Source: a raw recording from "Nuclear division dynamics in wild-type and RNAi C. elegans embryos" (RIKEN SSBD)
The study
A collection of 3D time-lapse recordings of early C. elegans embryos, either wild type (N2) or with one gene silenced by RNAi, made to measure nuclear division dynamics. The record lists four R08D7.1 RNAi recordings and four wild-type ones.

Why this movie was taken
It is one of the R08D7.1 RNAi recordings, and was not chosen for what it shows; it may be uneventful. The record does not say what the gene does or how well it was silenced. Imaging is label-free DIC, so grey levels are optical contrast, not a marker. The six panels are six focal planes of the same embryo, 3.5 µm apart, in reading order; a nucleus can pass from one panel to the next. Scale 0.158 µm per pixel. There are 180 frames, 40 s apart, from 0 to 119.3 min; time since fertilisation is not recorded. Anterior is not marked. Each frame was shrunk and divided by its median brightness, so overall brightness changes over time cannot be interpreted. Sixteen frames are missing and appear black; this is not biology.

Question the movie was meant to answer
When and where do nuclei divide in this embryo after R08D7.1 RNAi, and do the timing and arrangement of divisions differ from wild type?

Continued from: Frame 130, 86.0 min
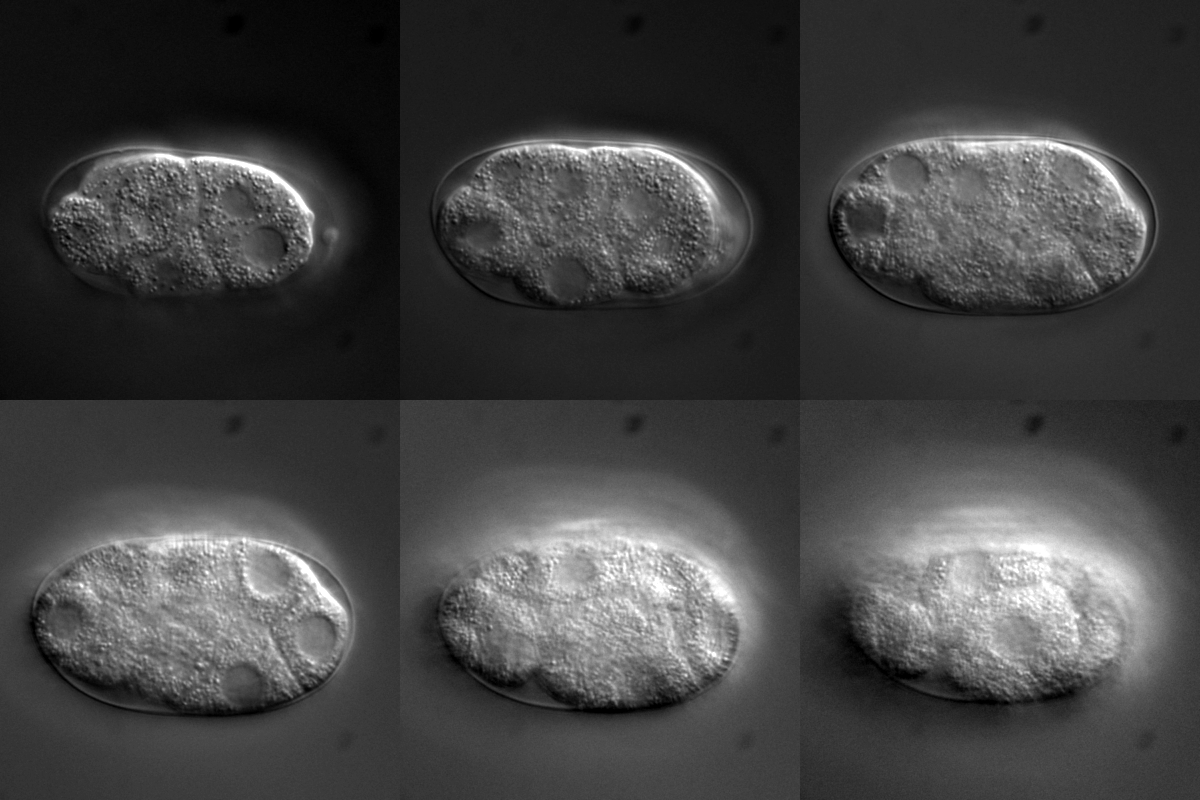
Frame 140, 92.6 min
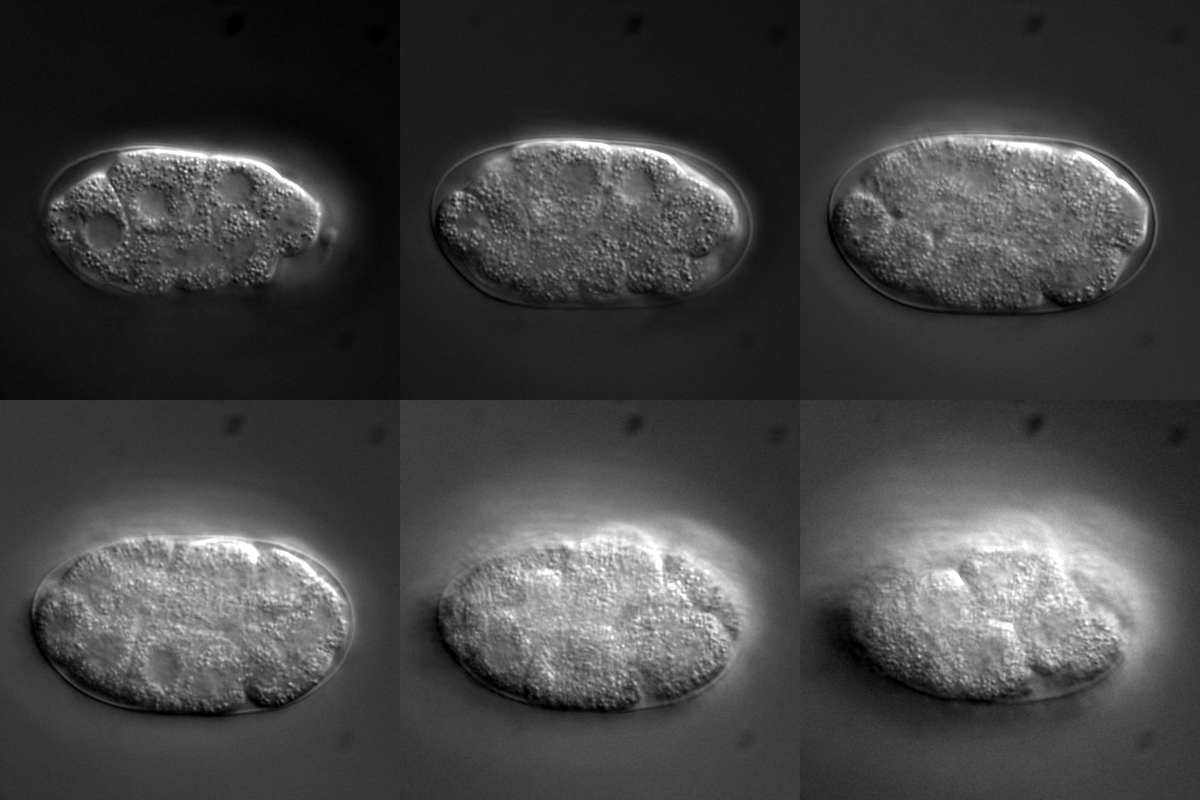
The eight AB cells have gone through mitosis almost together, while the MS, E and C daughters probably stay in interphase. Their nuclei are still crisp at 88.0 min, blur from about 89 min, first in the deep and anterior cells, and have mostly vanished by 91.3 min. The nucleus on the shallow flank lasts a little longer. By 92.6 min sharp new clefts and rounded bulges cut the deep layer and anterior end, so cytokinesis is probably under way toward sixteen AB cells, though daughters cannot all be counted.

Several smooth nuclei persist in the posterior and middle shallow planes, and another in the fourth plane. They probably belong to the recently divided MS, E and C lineages, although individual identities remain uncertain.

P3 rounds up within a sharp outline. Its nuclear disc is evident through 91.3 min but indistinct at 92.6 min, suggesting mitotic entry or a focal shift.

The AB interval is now roughly 20 min, slightly longer than the preceding 18; AB cycles also lengthen gradually in wild type. No RNAi defect is apparent.

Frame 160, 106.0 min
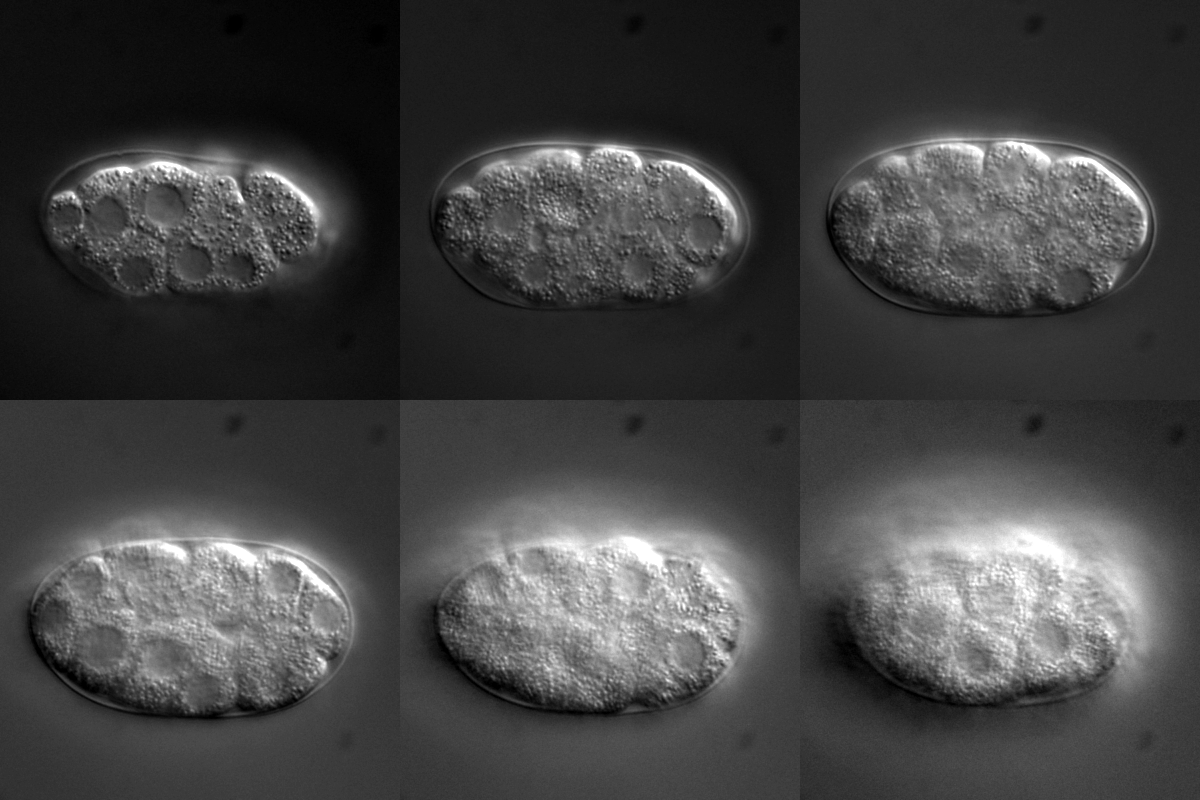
The AB daughters have returned to interphase, and the MS daughters are now dividing. Smooth nuclei re-form in the new AB cells from about 94.6 to 97.3 min, then enlarge and remain visible at 106.0 min, confirming completion of the previous round. The notches in the deep layer soften as these cells spread against one another.

A small cell appears at the posterior tip in the shallowest plane by 94.0 min and later shows its own small nucleus. It is probably P4, with D deeper, making mitosis more likely than a focal shift for P3's loss of its nucleus at 92.6 min.

Both probable MS daughters, one anterior and one just behind it, move up to a plane deeper and lose their crisp nuclei at 103.3 to 104.6 min. By 106.0 min a sharp oblique cleft and new rounded bulges cut this region, about 24–25 min after MS divided. That matches the 23 min reported for wild-type MS daughters (PMC4152275). The two large posterior shallow nuclei are E's daughters, as far as they can be followed from E's division, and they still lie at the surface in interphase. In wild type they begin to ingress at about this 26-cell stage, so gastrulation is not yet evident, but this is too early to call a defect.

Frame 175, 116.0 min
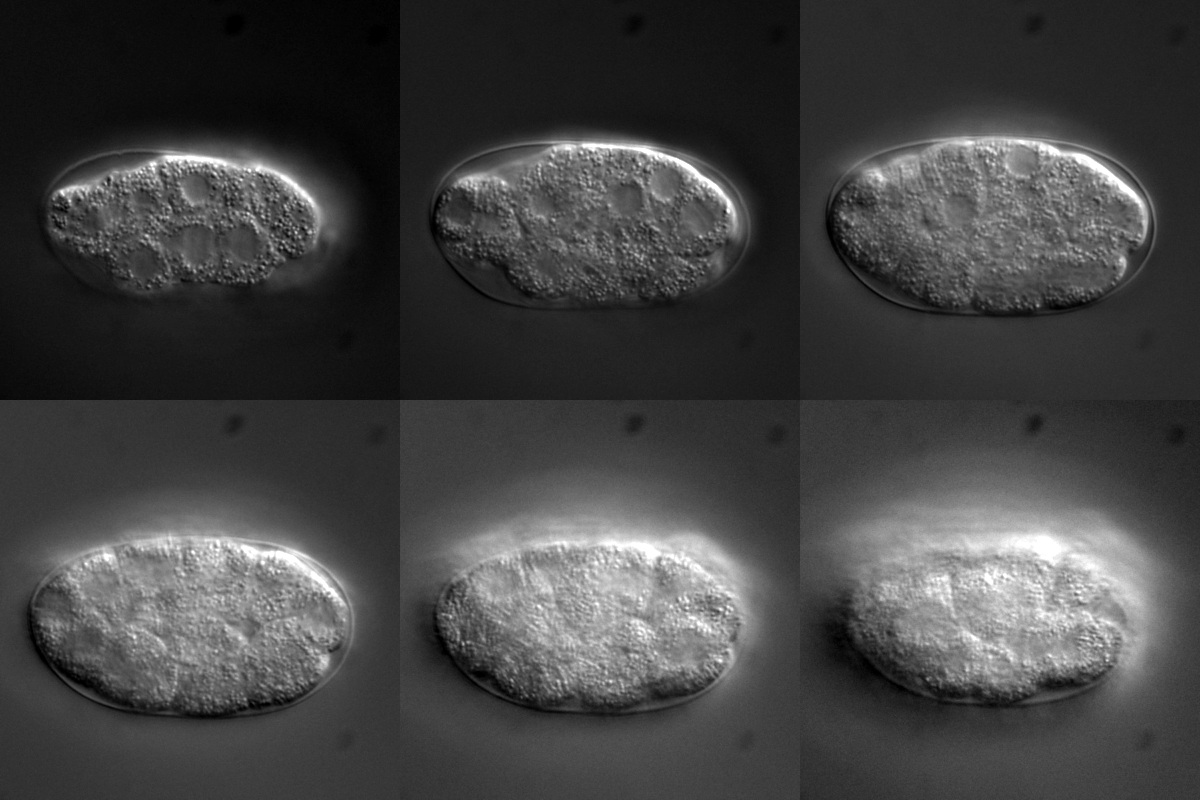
Both E daughters have divided early and at the surface, and the sixteen AB cells are now passing through their next mitosis. The anterior E daughter's nucleus swells and softens by 109.3 min and is a stretched clear zone at 110.0 to 110.6 min, as in anaphase. The posterior one follows within about a minute, and small nuclei re-form along this row by 112 to 114 min. Their cycle lasted about 29–30 min and ended about 6 min after the MS daughters divided.

In wild type this cycle takes about 42 min, ends about 19 min after the MS daughters divide, and includes ingression (PMC4152275). Here the cells stayed in the shallowest planes throughout. This is the clearest departure from wild type. Mutants that fail to make intestine also divide their E daughters early without starting gastrulation (PMC4152275), so weakened E fate or lost zygotic control could explain it; neither is visible here. C daughters would suit the timing, but they lie deep and dorsal. E's anterior daughter is faint for a few minutes after about 86 min, so its identity is probable rather than certain.

AB nuclei are mostly crisp through 110.6 min but have largely vanished from the middle and deep planes by 114.6 min. New clefts in the deep layer at 116.0 min suggest cytokinesis is starting, giving an AB interval of roughly 23 min. Two AB sisters on the shallow flank lag, with soft-edged nuclei still present.

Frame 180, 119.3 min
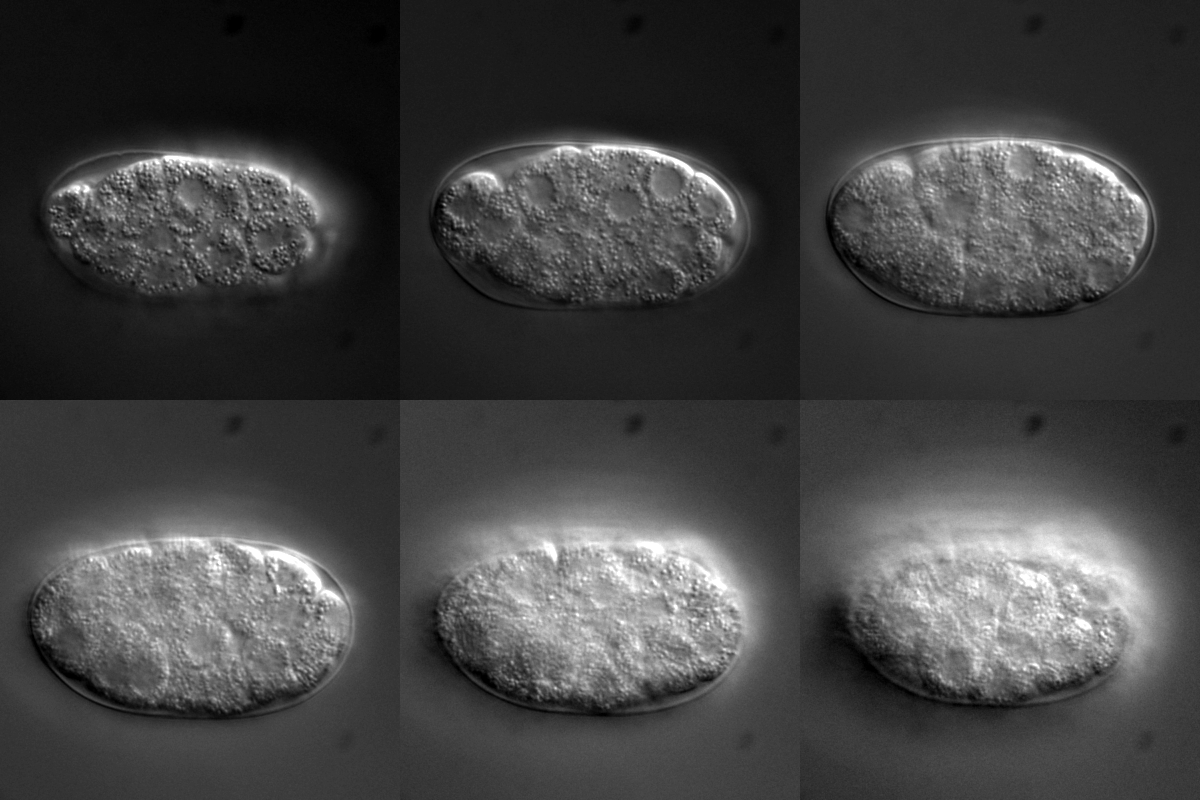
The AB cells are finishing cytokinesis as the recording ends, probably carrying this lineage from sixteen cells toward thirty-two. In the deepest plane, the broad profiles of 116.0 min give way by 117.3 to 118.0 min to a network of smaller cells. By 119.3 min, faint smooth discs within some of them suggest that envelopes are re-forming. A full count is not possible.

The soft-edged shallow pair divides a minute or two behind the deep cells. Their nuclei lose their separate outlines by 116.6 min and merge into a diffuse clear band by 117.3 min, as adjacent cells in mitosis would; clefts cut this region by 118.0 to 118.6 min, and several smaller cells are present at 119.3 min. These two are sister AB cells from the flank cell that divided near 92 min, so they belong to the same AB round and show how loose its synchrony has become.

Several nuclei in the shallow half stay crisp, probably E and MS granddaughters, so the lineages remain asynchronous. No ingression is visible, although wild-type E daughters would by now be moving inside. AB order and spacing look broadly normal; the E lineage, dividing early at the surface, does not. Lineage tracing in the replicate RNAi embryos is needed to show that silencing causes this.

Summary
The embryo divides a yolk-rich zygote into lineages with distinct clocks, using cortical polarity, off-centre spindles and cell contacts. Its nuclei exclude granules, so their loss and return report mitosis. Pronuclei appeared by 4 min, pseudocleavage peaked near 10.7 min, and the pronuclei met by 12.7 min, then centred and rotated by 16 min. The zygote cleaved at about 22–24 min into a larger AB and a smaller P1. AB was in anaphase by 37.3 min and P1 about 2 min later, giving four cells by 42 min. ABa and ABp cleaved near 54.7 min, EMS near 60 min and P2 by about 63 min, reaching eight cells. Further AB rounds came near 72.6, 92.6 and 116 min, with MS and E (about 81 min), C (about 84–86 min), probably P3 (about 92–94 min) and the MS daughters (about 104–106 min) dividing between them. The two E daughters then divided at about 110–111 min, early and still at the surface. AB cells were finishing another round, probably toward thirty-two, when recording ended.

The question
The movie answers this partly. Division times and positions are clear up to eight cells: 28.0 min shows the unequal first division, 37.3–42.0 min AB before P1, and 54.7–65.3 min AB, then EMS, then P2. At 79.3 min twelve nuclei can be accounted for, and the order and arrangement match wild type to this point. The E lineage then departs from it. Its daughters divided about 29–30 min after E and about 6 min after the MS daughters, against about 42 and 19 min in wild type (PMC4152275), and did not ingress. The MS daughters' cycle, about 24 min, matches the published 23 min, so this is not general acceleration. Overall pace was slower than in the two wild-type recordings compared: nuclei of the sixteen-AB stage appeared about 78 min after centred pronuclei, against about 61–62 min. Temperature and knockdown level are unknown, so slowness alone cannot be blamed on RNAi, and one embryo cannot establish the E phenotype.

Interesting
1. Both E daughters divided early without ingressing. Early division and failed gastrulation go together in embryos that do not make intestine, whereas loss of *wee-1.1* shortens this cycle (to about 32 min) without affecting gastrulation (PMC4152275). The combination here therefore suggests weakened E fate or zygotic expression, beyond a cell-cycle change alone. Confidence is fairly high for the timing, moderate for identity (one daughter is faint for a few minutes) and low for cause. Histone-marked lineaging of all four RNAi embryos with *end-1*, *end-3* and *wee-1.1* reporters would test it.

2. The sixteen-AB cycle also looks short, about 23–24 min against a published 28 min (PMC4152275), although the earlier AB cycles here ran slower than in the two wild-type recordings. AB intervals still lengthened over four rounds (about 17, 18, 20, 23 min), but perhaps less than they should. Loss of *wee-1.1* gives a similar 24 min, so the AB and E effects may share a cause. Confidence is low to moderate, since temperature differs between studies. Timing this cycle against MS in all eight recordings would test it.

3. E's nucleus sank about 3–4 µm between 65 and 73 min, then rose back by about half of that. The descent began before the AB cells entered mitosis, so neighbours' mitotic rounding cannot be its only cause; a partial roll of the embryo is likely to contribute. Confidence is moderate for the movement, low for the cause. Membrane-labelled 3D tracking, with and without laser-delayed AB mitosis, would separate them.

